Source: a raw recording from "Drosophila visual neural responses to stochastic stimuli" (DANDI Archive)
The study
The authors alter ion channel expression or block synaptic output in single cell types of the fly motion-detection circuit, and image the direction-selective T4 (light edges) and T5 (dark edges) neurons to ask how input timing sets speed tuning.

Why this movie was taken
It is one of many recordings, collected to compare manipulated flies with controls; it was not chosen for what it shows. By its label (T4T5_GC6f_TNT) this is a genetic control: a tetanus toxin transgene with no target cell type. A living female fly's optic lobe is imaged by two-photon (930 nm) with GCaMP6f, brighter when calcium rises. Left: fluorescence, fixed contrast. Right: dF/F against each pixel's 25th percentile in this clip, black -64.9%, white +510.5%, so mid-dark is not a decrease. Clip 0 to 59.69 s, 195 frames, about 0.31 s apart, each averaging 4 raw frames, so faster changes are blurred; the 13 Hz rate is stated but the file is inconsistent. Only the first 780 of 12762 raw frames are included. Frames appear already motion-corrected (black margins, possible jumps); 1 px smoothing. Visual stimuli were used in the session, but their content and times in this clip are not stored. Stripes or uniform flicker are probably stray stimulus light. Scale unknown; the view may be rotated or mirrored.

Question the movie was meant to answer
In control flies, does calcium in T4 and T5 neurons change during the session, and if so where and when?

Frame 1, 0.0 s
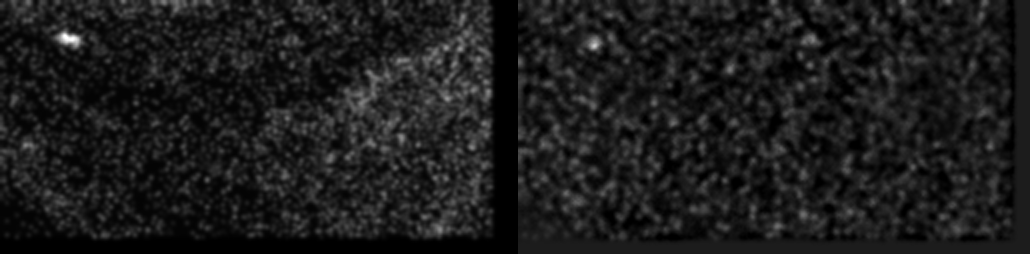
T4 and T5 neurons are the fly's first direction-selective motion detectors. From other work, T4 dendrites in the medulla combine differently timed inputs from cells such as Mi1, Tm3, Mi4, Mi9 and CT1 to detect moving light edges, while T5 dendrites in the lobula use Tm1, Tm2, Tm4, Tm9 and CT1 for dark edges. Both send axons to four lobula plate layers, each tuned to one direction. When inputs coincide in the preferred order, the cell depolarizes, voltage-gated channels admit calcium and GCaMP6f brightens. Tetanus toxin would cleave synaptobrevin and block release, but no cell type is targeted here, so the circuit should signal normally and set the reference for silenced flies.

At the start the population looks quiet. A broad, diffusely labelled region with an oblique border is probably neuropil packed with fine T4/T5 processes, though I cannot assign it to lobula plate, lobula or medulla. It sits near baseline in dF/F, where grain resembles photon noise, as in the close-up. One compact structure lying apart from it is much brighter and modestly above its own baseline; it could be a neurite, terminal or soma with high resting calcium or reporter, so brightness alone does not show activity.

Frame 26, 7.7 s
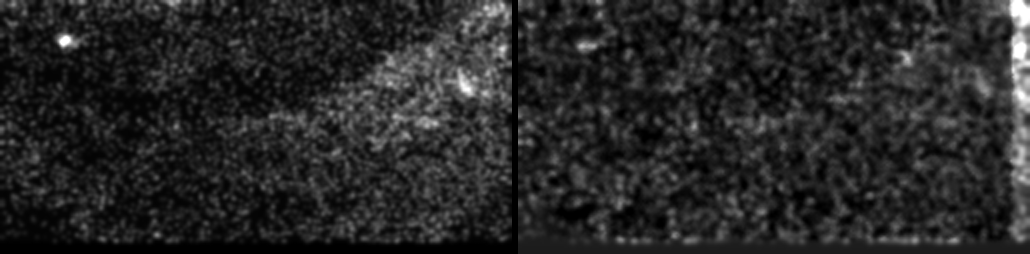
A large share of the T4/T5 processes in the neuropil fired a calcium burst and then recovered. GCaMP6f jumped between 0.3 and 0.6 s and came in three surges, near 0.6, 2.5 and 3.7 to 4.0 s, in separate patches beside dimmer neighbours. The middle patch led the first surge; by 4.0 s it was fading while those flanking it were near their maximum, and by 5.2 s nearly all had returned to baseline. This supports the region being responsive neuropil.

Such patchiness fits direction-tuned or retinotopically local groups that receive well-timed input in turn. GCaMP6f decays within a few tenths of a second to a second, so repeated surges suggest renewed drive before pumps and exchangers had cleared the calcium. The unlabelled tissue and the isolated compact structure stayed level, which argues against a global light change. The burst began as recording started, so the onset of stimulation or of laser scanning could have triggered it as well as motion.

A smaller, local rise then followed at the neuropil's outer part, one of the sites of the first burst. It brightened from 6.8 to 7.1 s and remains at 7.7 s as a short elongated process, while the rest of the neuropil is near rest. The intense strip at the margin is a motion-correction artefact.

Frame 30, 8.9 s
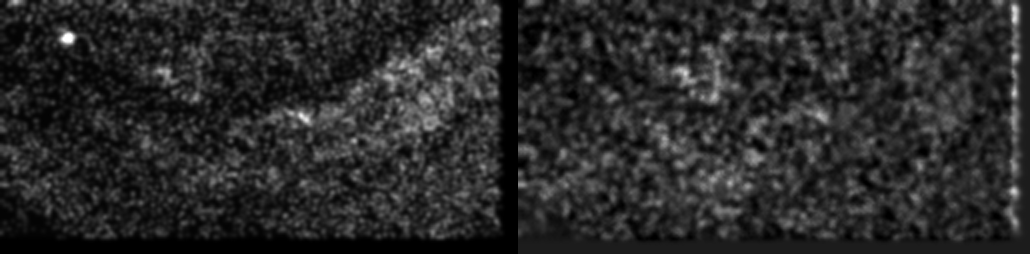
A second response is beginning outside the neuropil, while the neuropil's own local signal ends. The small elongated process in the neuropil dimmed at 8.0 s and was lost by 8.3 s, a fall that fits GCaMP6f decay after brief calcium entry, although the brain also shifted sideways at that moment.

In dimly labelled tissue between the compact structure and the neuropil, signal is faintly raised from about 8.3 s and forms a small irregular cluster by 8.6 to 8.9 s, four to five times the usual fluctuation there. Part of the tissue beyond the neuropil's tapering end rises weakly with it. A short process at the tapering end also brightens, but only in this last frame. At the same time, unlabelled tissue has started to brighten evenly from about 8 s, probably stray light from a stimulus display that is getting brighter. T4 neurons respond to brightening motion and T5 to darkening (PMC5582866), so T4 processes are the likelier source, though both types carry the reporter. The compact structure stays bright throughout.

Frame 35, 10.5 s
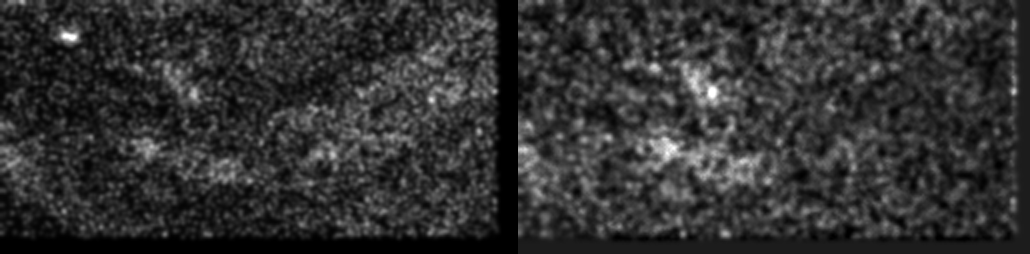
A second calcium rise is under way in T4/T5 processes outside the oblique neuropil, which does not join it. The cluster between the compact structure and the neuropil persisted through 9.5 s, weakened at 9.8 s, then regained a bright focus by 10.2 s. At the same time a separate group beyond it, farther from the compact structure, brightened sharply, and by 10.5 s a patchy band reached from there toward the neuropil's tapering end.

The even light in unlabelled tissue has roughly doubled since 8 s, so the display is probably brightening while these groups are recruited. Spread from one neighbouring group to the next then fits a bright edge crossing adjacent receptive fields, which would favour T4, though the stimulus itself is not recorded. The stray light is uniform and cannot pick out these patches, but it raises dF/F everywhere, most of all in dim tissue, so only brightness above the surroundings counts as calcium. Sideways shifts do not explain the groups, which hold their places when the tissue is aligned; a change of depth cannot be excluded. The short process at the tapering end had faded by 9.2 s, so it gives no evidence of sustained activity.

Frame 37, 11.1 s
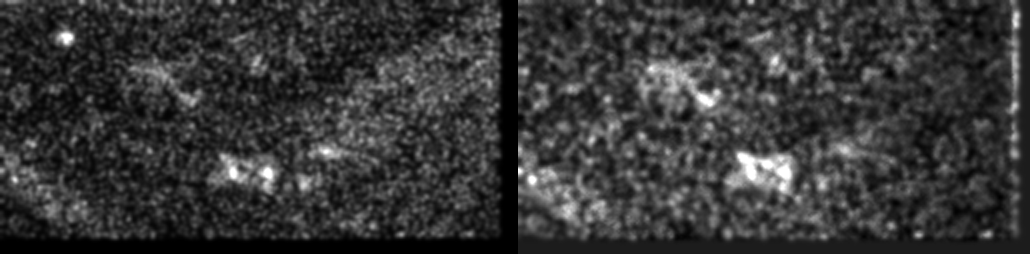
Calcium in the second response now climbs strongly in one T4/T5 group while the group behind it falls back. At 10.5 s, GCaMP6f was raised along the patchy band, most at the end farthest from the oblique neuropil. By 10.8 s that end had mostly faded as the part nearer the neuropil brightened, and by 11.1 s that part forms compact varicose foci, probably terminals or dendritic tufts with calcium channels open. The foci read near the top of the dF/F scale, partly because stray light has raised this dim tissue's level. The peak moves along the band toward the neuropil within about 0.9 s while the light keeps rising evenly, which fits a bright edge leaving some receptive fields and entering others.

The cluster nearer the compact structure stays active and extends away from the neuropil, and another labelled zone at the field's far edge is raised at 10.8 and 11.1 s. Most of the oblique neuropil remains near baseline, with a moderate rise only at its tapering end. A fine neurite appears beneath the band at 10.8 s; it may have filled with calcium or come into the plane. The travel itself survives alignment of the tissue, so sideways movement does not create it.

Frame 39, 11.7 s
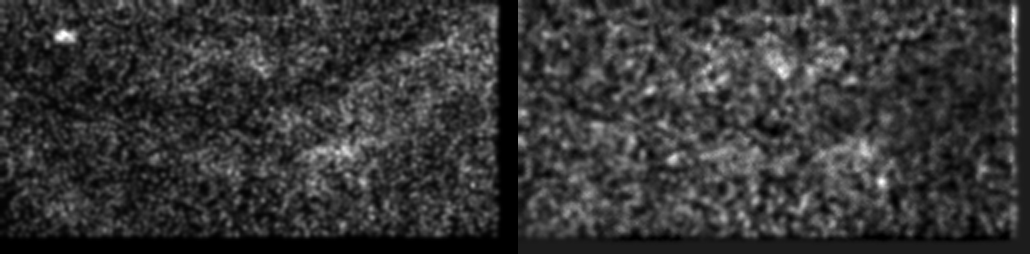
The second T4/T5 response leaves the band and moves on into the neuropil's tapering end. The varicose foci that peaked at 11.1 s kept about half their added GCaMP6f signal at 11.4 s and had returned to baseline by 11.7 s. That pace is compatible with channels closing and pumps and exchangers clearing the calcium, with GCaMP6f following. The cluster nearer the compact structure and the zone at the far edge fell over the same interval.

Processes at the tapering end behave differently: they were already raised at 11.1 s, and at 11.4 and 11.7 s they hold their highest level, first as compact foci and then as a diffuse patch. A small group in the dim tissue facing the neuropil's upper border also brightens for the first time and is highest at 11.7 s. The groups therefore did not fall together. The order, from the far end of the band to its near part and then the tapering end over about 1.5 s, strengthens the reading of an edge crossing neighbouring receptive fields while the display brightens. Depth changes cannot be ruled out, but one shift of focus would not produce this ordered handover. Most of the oblique neuropil still does not respond.

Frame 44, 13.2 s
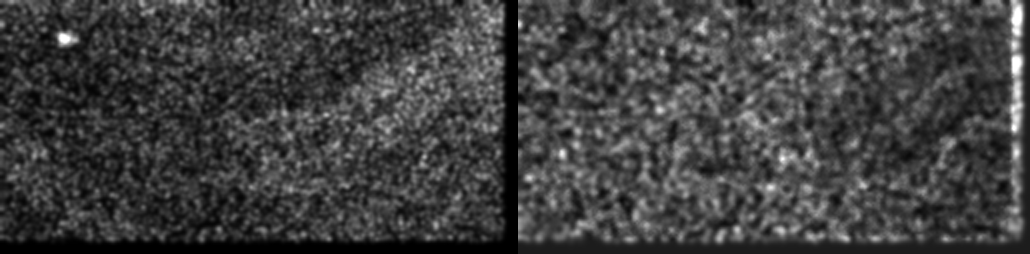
The T4/T5 population is returning to rest. Residual GCaMP6f signal in processes at the neuropil's tapering end fell to about a third by 12.0 s and was close to baseline by 12.3 s, and the band and the cluster nearer the compact structure have returned to their resting level. The small group facing the neuropil's upper border is the exception: it fades slowly and is still weakly raised at 12.9 s, which suggests continued weak drive or slow calcium clearance there.

No new group is recruited, although the even light in unlabelled tissue climbs to nearly its highest level by about 12.6 s. Calcium thus falls while the light stays high, so these cells respond to the change or to the passing edge, not to steady brightness. That is expected of motion detectors, and pumps and exchangers can now hold calcium low.

The oblique neuropil keeps its broad resting label with little added signal. Faint structure in the dim tissue is harder to see because stray light adds noise. The compact structure remains bright through the quiet period, which fits high resting calcium or reporter better than stimulus-driven activity. The strip at the margin reflects brain movement, not calcium.

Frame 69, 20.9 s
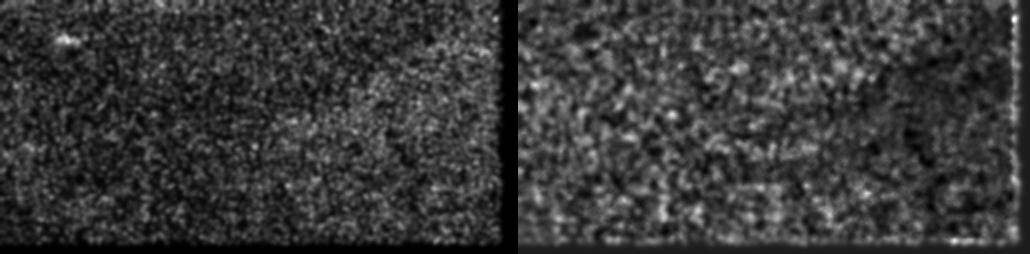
The T4/T5 population stays at rest through these eight seconds while the field remains evenly bright. Stray light in unlabelled tissue sits on a plateau, more than twice its starting level, and no group repeats the patchy bursts of the first 12 s. Steady light therefore does not drive these neurons measurably, as expected if they need a moving contrast. A thin, looped outline at the neuropil's tapering end stands out for a single frame at 13.5 s and is too brief to call a response, and a faint residue facing the neuropil's upper border is gone by about 14.5 s.

GCaMP6f in the oblique neuropil keeps its resting label once the added light is discounted. The neuropil looks darker and smoother in dF/F because the same added light is a smaller fraction of its higher baseline, not because the cells are inhibited.

A raised strip along the neuropil's upper border at 17.2 s is mostly gone by 18.5 s. It follows the border and coincides with a shift of the tissue, so labelled neuropil probably moved over dimmer tissue. The compact structure switches between round and elongated, most simply because sideways jitter is blurred within each averaged frame. Its dimmer moments at 19.7 and 20.9 s lie within its ordinary variation.

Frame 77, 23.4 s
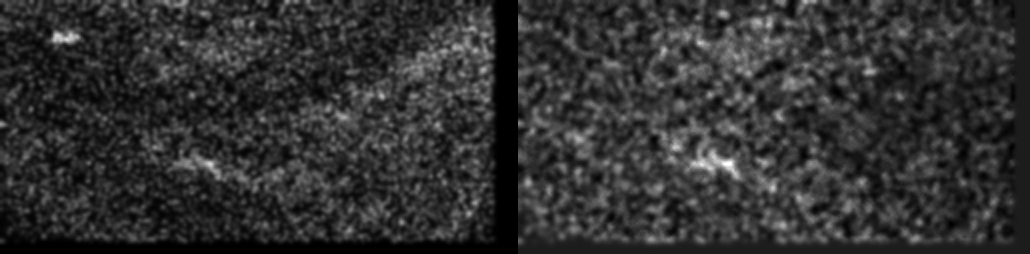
A new calcium rise begins in a few T4/T5 processes as the field starts to darken. The population stayed quiet through 22.5 s, but the even light in unlabelled tissue began to fall near 22 s. By 23.1 s GCaMP6f was faintly raised in the dim tissue beyond the neuropil's tapering end, and by 23.4 s part of that zone had become a bright, irregular, branching focus. Its shape suggests connected neurites or clustered terminals whose calcium channels have opened. A weaker, diffuse patch also appears in the dim tissue between the compact structure and the neuropil.

These zones lie beside the groups that were active near 10.5 to 11 s but do not coincide with them: the focus sits between the far and near parts of the earlier band, and the diffuse patch lies apart from the earlier cluster. Different neighbouring processes respond when the light falls than when it rises. T5 neurons respond to moving dark edges (PMC5582866), so this is what a dark edge reaching T5 processes would give, though T4 and T5 share the label and cannot be separated here. The rise stands out well above the usual fluctuation and survives alignment of the tissue. The neuropil's added signal stays low, so the response is local.

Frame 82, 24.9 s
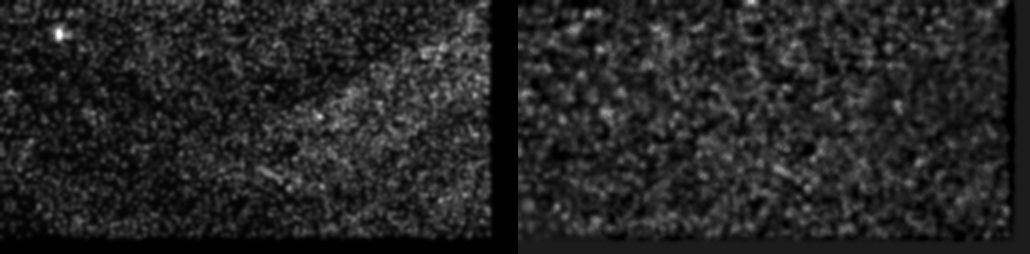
The response to the darkening field is brief and moves toward the neuropil before it fades. By 23.7 s the branching focus beyond the tapering end had broken into weaker spots, and the raised signal lay closer to the neuropil. By 24.0 s the first focus was back near rest, while the diffuse patch between the compact structure and the neuropil stayed raised at 23.7 s and was fading at 24.0 s. By 24.6 to 24.9 s only a weak rise remains at the tapering end, where a thin neurite is visible with slightly raised dF/F. A few cells thus seem to have received short, well-timed input in turn and cleared the calcium.

This progression along the tissue, while the even light continues to fall, fits a dark edge crossing neighbouring receptive fields, and so T5 activity, though the stimulus is not recorded. The signal is weaker than in the response to brightening near 11 s. The dim tissue darkens at the same pace throughout the field, labelled or not, so that darkening is lost stray light and not a change of focal plane; it also makes the neuropil's border look sharper. The compact structure remains bright, independent of these changes.

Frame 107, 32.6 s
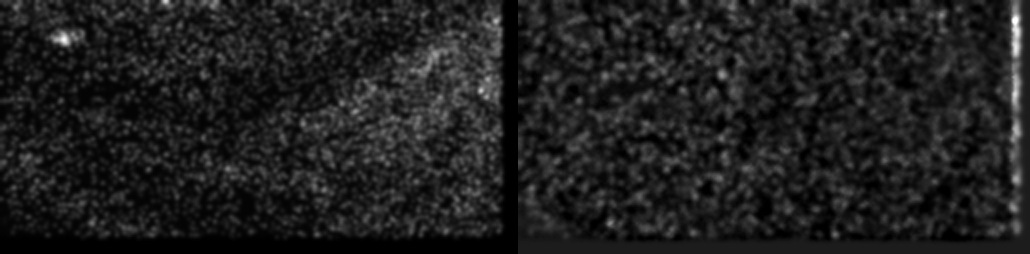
The last weak activity reaches the neuropil's edge, and the T4/T5 population then rests while the field is dark. At 25.2 s a small focus persists at the tapering end. From 27.1 to 27.7 s GCaMP6f rises modestly in the part of the neuropil just behind its tapering end, a site that joined the first burst. This keeps its place when the tissue is aligned, so a small calcium rise is likelier than refocusing, although at about four times the usual fluctuation it is weak. Coming after the activity beyond the tapering end at 23.4 s, it could be the tail of a slow sweep toward the neuropil, but the stray light had already reached its lowest level by about 26 s, so the link with darkening is uncertain. A broader brightening near 28.9 s stays within the noise.

From about 28 s to the end of this interval no group is active. The neuropil looks brighter and its border crisper than before mainly because the even light has gone. The zones active near 11 and 23 s remain dark, so darkness without change leaves these cells as quiet as steady light did. The compact structure stays bright with little dF/F, favouring high resting signal. The bright margin strip is motion correction, not calcium.

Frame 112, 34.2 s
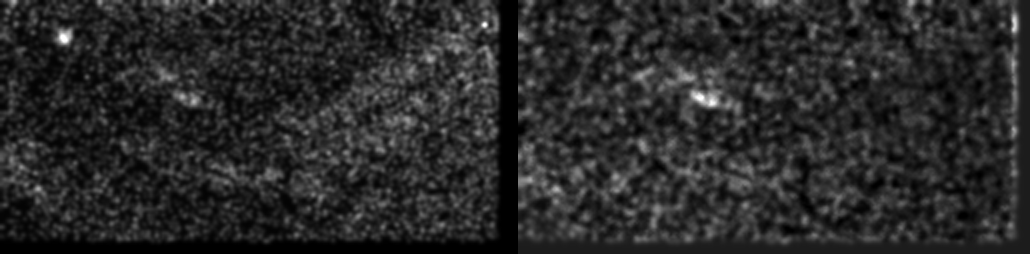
Calcium rises again in local T4/T5 processes after several seconds at rest, and once more the field is brightening. The even light in unlabelled tissue starts to climb at about 33 s. At 33.2 s GCaMP6f rises faintly beyond the oblique neuropil's tapering end, and by 33.5 s this becomes a weak, patchy band, strongest at 33.8 s at its far end. A group between the compact structure and the neuropil appears at 33.5 s, forms an oblique string of foci by 33.8 s, and concentrates into one bright elongated focus at 34.2 s as the band weakens. These may be neurites or terminals admitting calcium in turn as a stimulus reaches different receptive fields.

The far end of the band and the cluster are the same places that rose with the light near 10 to 11 s. That makes a second response to brightening likely, with T4 the favoured source. The response at 23.4 s belonged to the darkening phase and used neighbouring processes, so the two brightening responses are about 24 s apart. The band is much weaker this time. Sideways movement does not account for the match, since the sites coincide once the tissue is aligned. Most of the neuropil stays near baseline, so the response is local.

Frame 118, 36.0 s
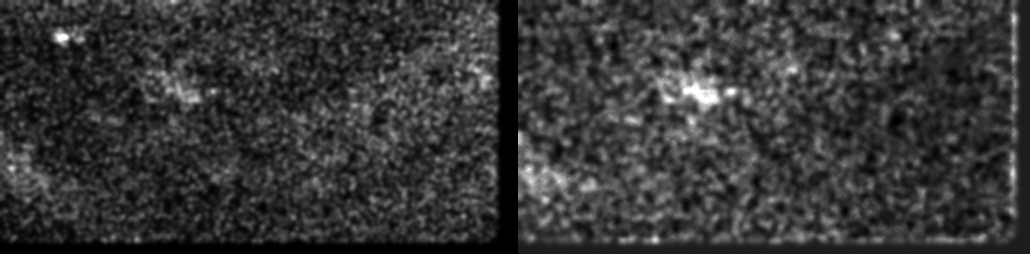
The T4/T5 group between the compact structure and the oblique neuropil stays active while the field keeps brightening, and its calcium rises in two steps. GCaMP6f spreads at 34.5 s from the single focus along an oblique string, weakens to a diffuse streak by 35.1 s and a faint remnant at 35.4 s, then recovers at 35.7 s. By 36.0 s it forms a larger cluster of foci, its highest level in this response. The labelled zone at the field's far edge rises with it, and so does the small group facing the neuropil's upper border, from 35.7 s. These neurites or terminals have probably received a second bout of well-timed input, reopening calcium channels before the first rise had fully cleared.

All three places also rose with the light near 11 s, which favours a repeated local response, probably of T4 processes. The near part of the band beyond the tapering end, the brightest site near 11 s, shows only weak signal, so the repeat is partial. The even light has risen about twofold and inflates dF/F throughout the dim tissue, but it cannot select these groups or produce the dip and recovery. A change of depth might contribute to the dip. The neuropil itself adds little beyond the light.

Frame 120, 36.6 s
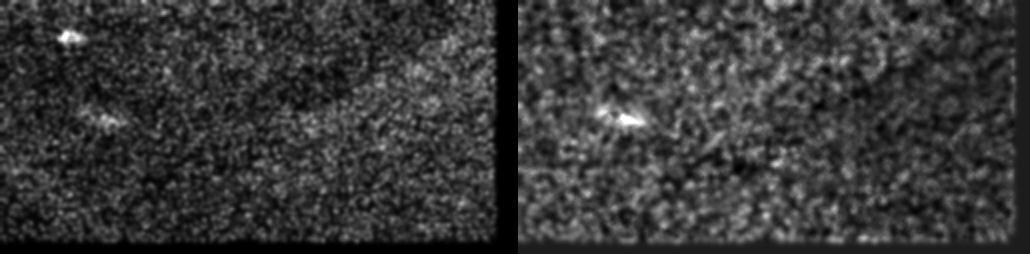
Calcium activity passes from one T4/T5 group to another: the cluster between the compact structure and the oblique neuropil declines as a separate group, farther from the neuropil, rises. At 36.3 s the cluster's GCaMP6f thins into an oblique streak while the second group appears as a slender, neurite-like focus where only a weak spot had been at 36.0 s. By 36.6 s the cluster is close to rest, the far-edge zone has faded too, and the new focus is bright in both fluorescence and dF/F. Because both groups are visible at 36.3 s, this is not one structure sliding sideways.

A bright edge leaving some receptive fields and entering others would give this order, and the even light is just completing its rise. The handover runs away from the neuropil, however, whereas the activity near 11 s travelled toward it along the band, so one edge moving steadily across one map does not explain both; separate directional subgroups or layers may be involved. The focus was not among the sites active near 11 s, and losing most of the cluster's signal within one 0.3 s frame is fast for GCaMP6f, so a change of depth remains possible for this exchange. The neuropil stays near baseline, so the change is local.

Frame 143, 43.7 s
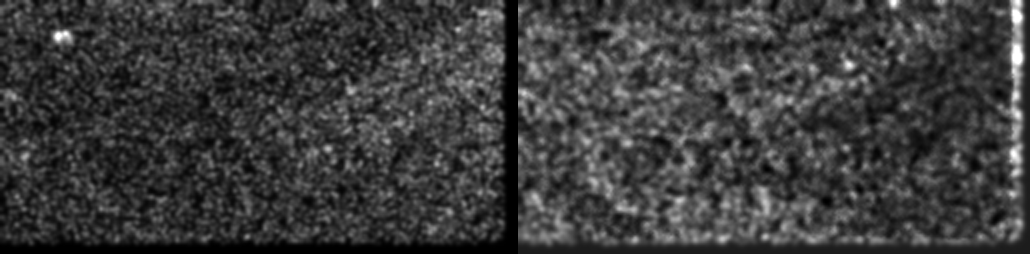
The T4/T5 population returns to rest and stays there for about seven seconds under steady light. The slender focus that was bright at 36.6 s had lost nearly four fifths of its added signal by 36.9 s and was at rest by 37.5 s. Calcium clearance could do this only if drive stopped at once, because one frame is close to GCaMP6f's own decay time, so a small change of depth may have helped. The cluster nearer the oblique neuropil stays silent too, and no third group is recruited.

The light in unlabelled tissue reached its plateau near 37 s, and activity ended with the rise, as it did on the first brightening. Steady brightness again gives no measurable drive, as expected of motion detectors, though transients under a third of a second would be blurred. Pinpoint spots at 39.1 and 42.5 s do not persist and are probably noise. The neuropil again looks darker than its surroundings in dF/F because the added light is a smaller fraction of its baseline, not because calcium fell. The compact structure stays bright, and its changes between elongated and round most simply reflect sideways jitter.

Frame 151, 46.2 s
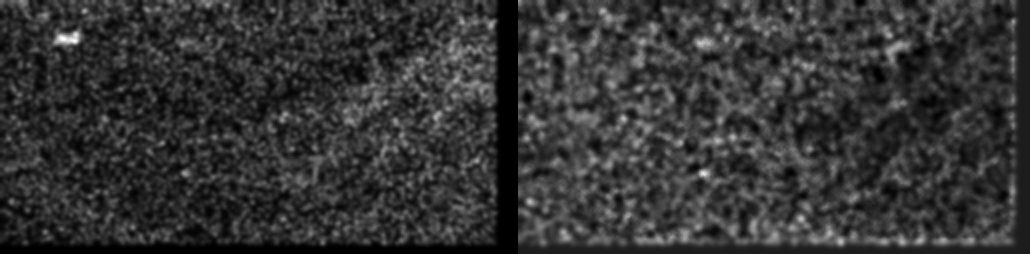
The T4/T5 population stays at rest for another 2.5 s, and none of the groups active near 11, 23 or 34 s shows a rise above photon noise. The even light leaves its plateau near 45 s and is falling by 46.2 s, so the field is entering a second darkening. Earlier responses accompanied changes of light, with brightening near 8 to 12 s and 33 to 37 s and darkening near 22 to 26 s. The quiet up to now therefore does not count against repetition; the cells have so far seen mainly steady brightness and the first part of a fall. At the previous darkening the first clear signal came about a second after the fall began.

GCaMP6f in the oblique neuropil keeps its resting label. The slightly raised strip along its upper border from 44.0 to 45.2 s follows the border as the tissue shifts, so it probably reflects labelled neuropil moving over dimmer tissue. A thin, forked neurite seen at the tapering end at 46.2 s has little dF/F and is probably anatomy brought into view. The compact structure changes shape and brightness within its ordinary jitter, independent of the light.

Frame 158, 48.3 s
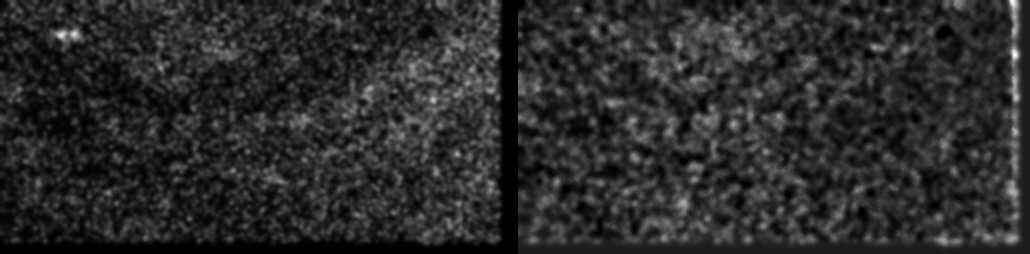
The T4/T5 population stays near rest for most of these two seconds, but a weak rise may be starting as the field darkens. The even light in unlabelled tissue falls steadily throughout. At 48.3 s GCaMP6f is faintly and diffusely raised in the dim tissue between the compact structure and the oblique neuropil. The place coincides with the diffuse patch seen at 23.4 to 23.7 s, in the previous darkening, and not with the cluster active at 36 s. It is about four times the usual fluctuation and is seen in one frame only, so it is a possible, weak response to darkening, most simply of T5 processes. The branching focus of 23.4 s does not return.

Processes at the neuropil's tapering end brighten at 47.7 s as a short streak with a small dF/F rise, spread into a diffuse patch at 48.0 s and fade by 48.3 s. A brief local calcium rise is possible, but the signal is barely above noise and the tissue shifts at the same moments. The forked neurite seen at 46.2 s is gone by 46.5 s. The compact structure's two-lobed look at 48.3 s is most simply sideways jitter blurred within the frame.

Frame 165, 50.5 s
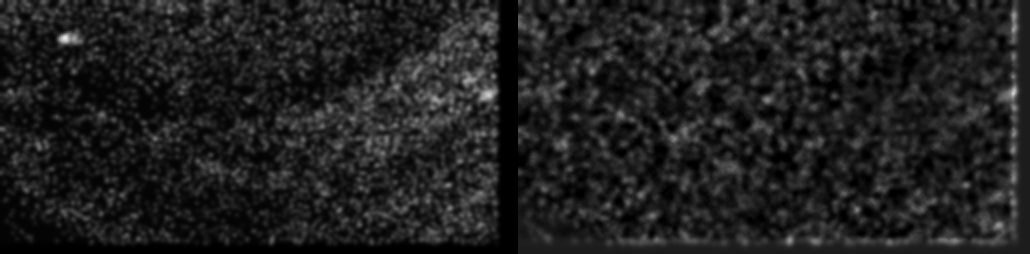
The T4/T5 groups outside the neuropil settle back to rest while the field finishes darkening. GCaMP6f between the compact structure and the oblique neuropil is already less distinct at 48.6 s and at rest by 49.8 s, without forming the bright foci seen near 11 and 36 s. If calcium entered a few neurites there, it was brief. The dim tissue darkens broadly from 48.3 to 50.5 s because the even stray light is lost from labelled and unlabelled tissue alike; that also sharpens the neuropil's border, so no change of focal plane is needed. This second darkening has drawn a much weaker response outside the neuropil than the first, so whatever repeats is not answered equally each time.

The outer part of the neuropil, active in the first burst and near 7 s, is slightly raised from about 49 s, and at 50.5 s a small process there is brighter with a slight dF/F rise. It lies beside the shifting correction margin, so on this evidence a weak calcium rise and labelled tissue moving into view are both possible. The compact structure stays bright while changing shape, as before.

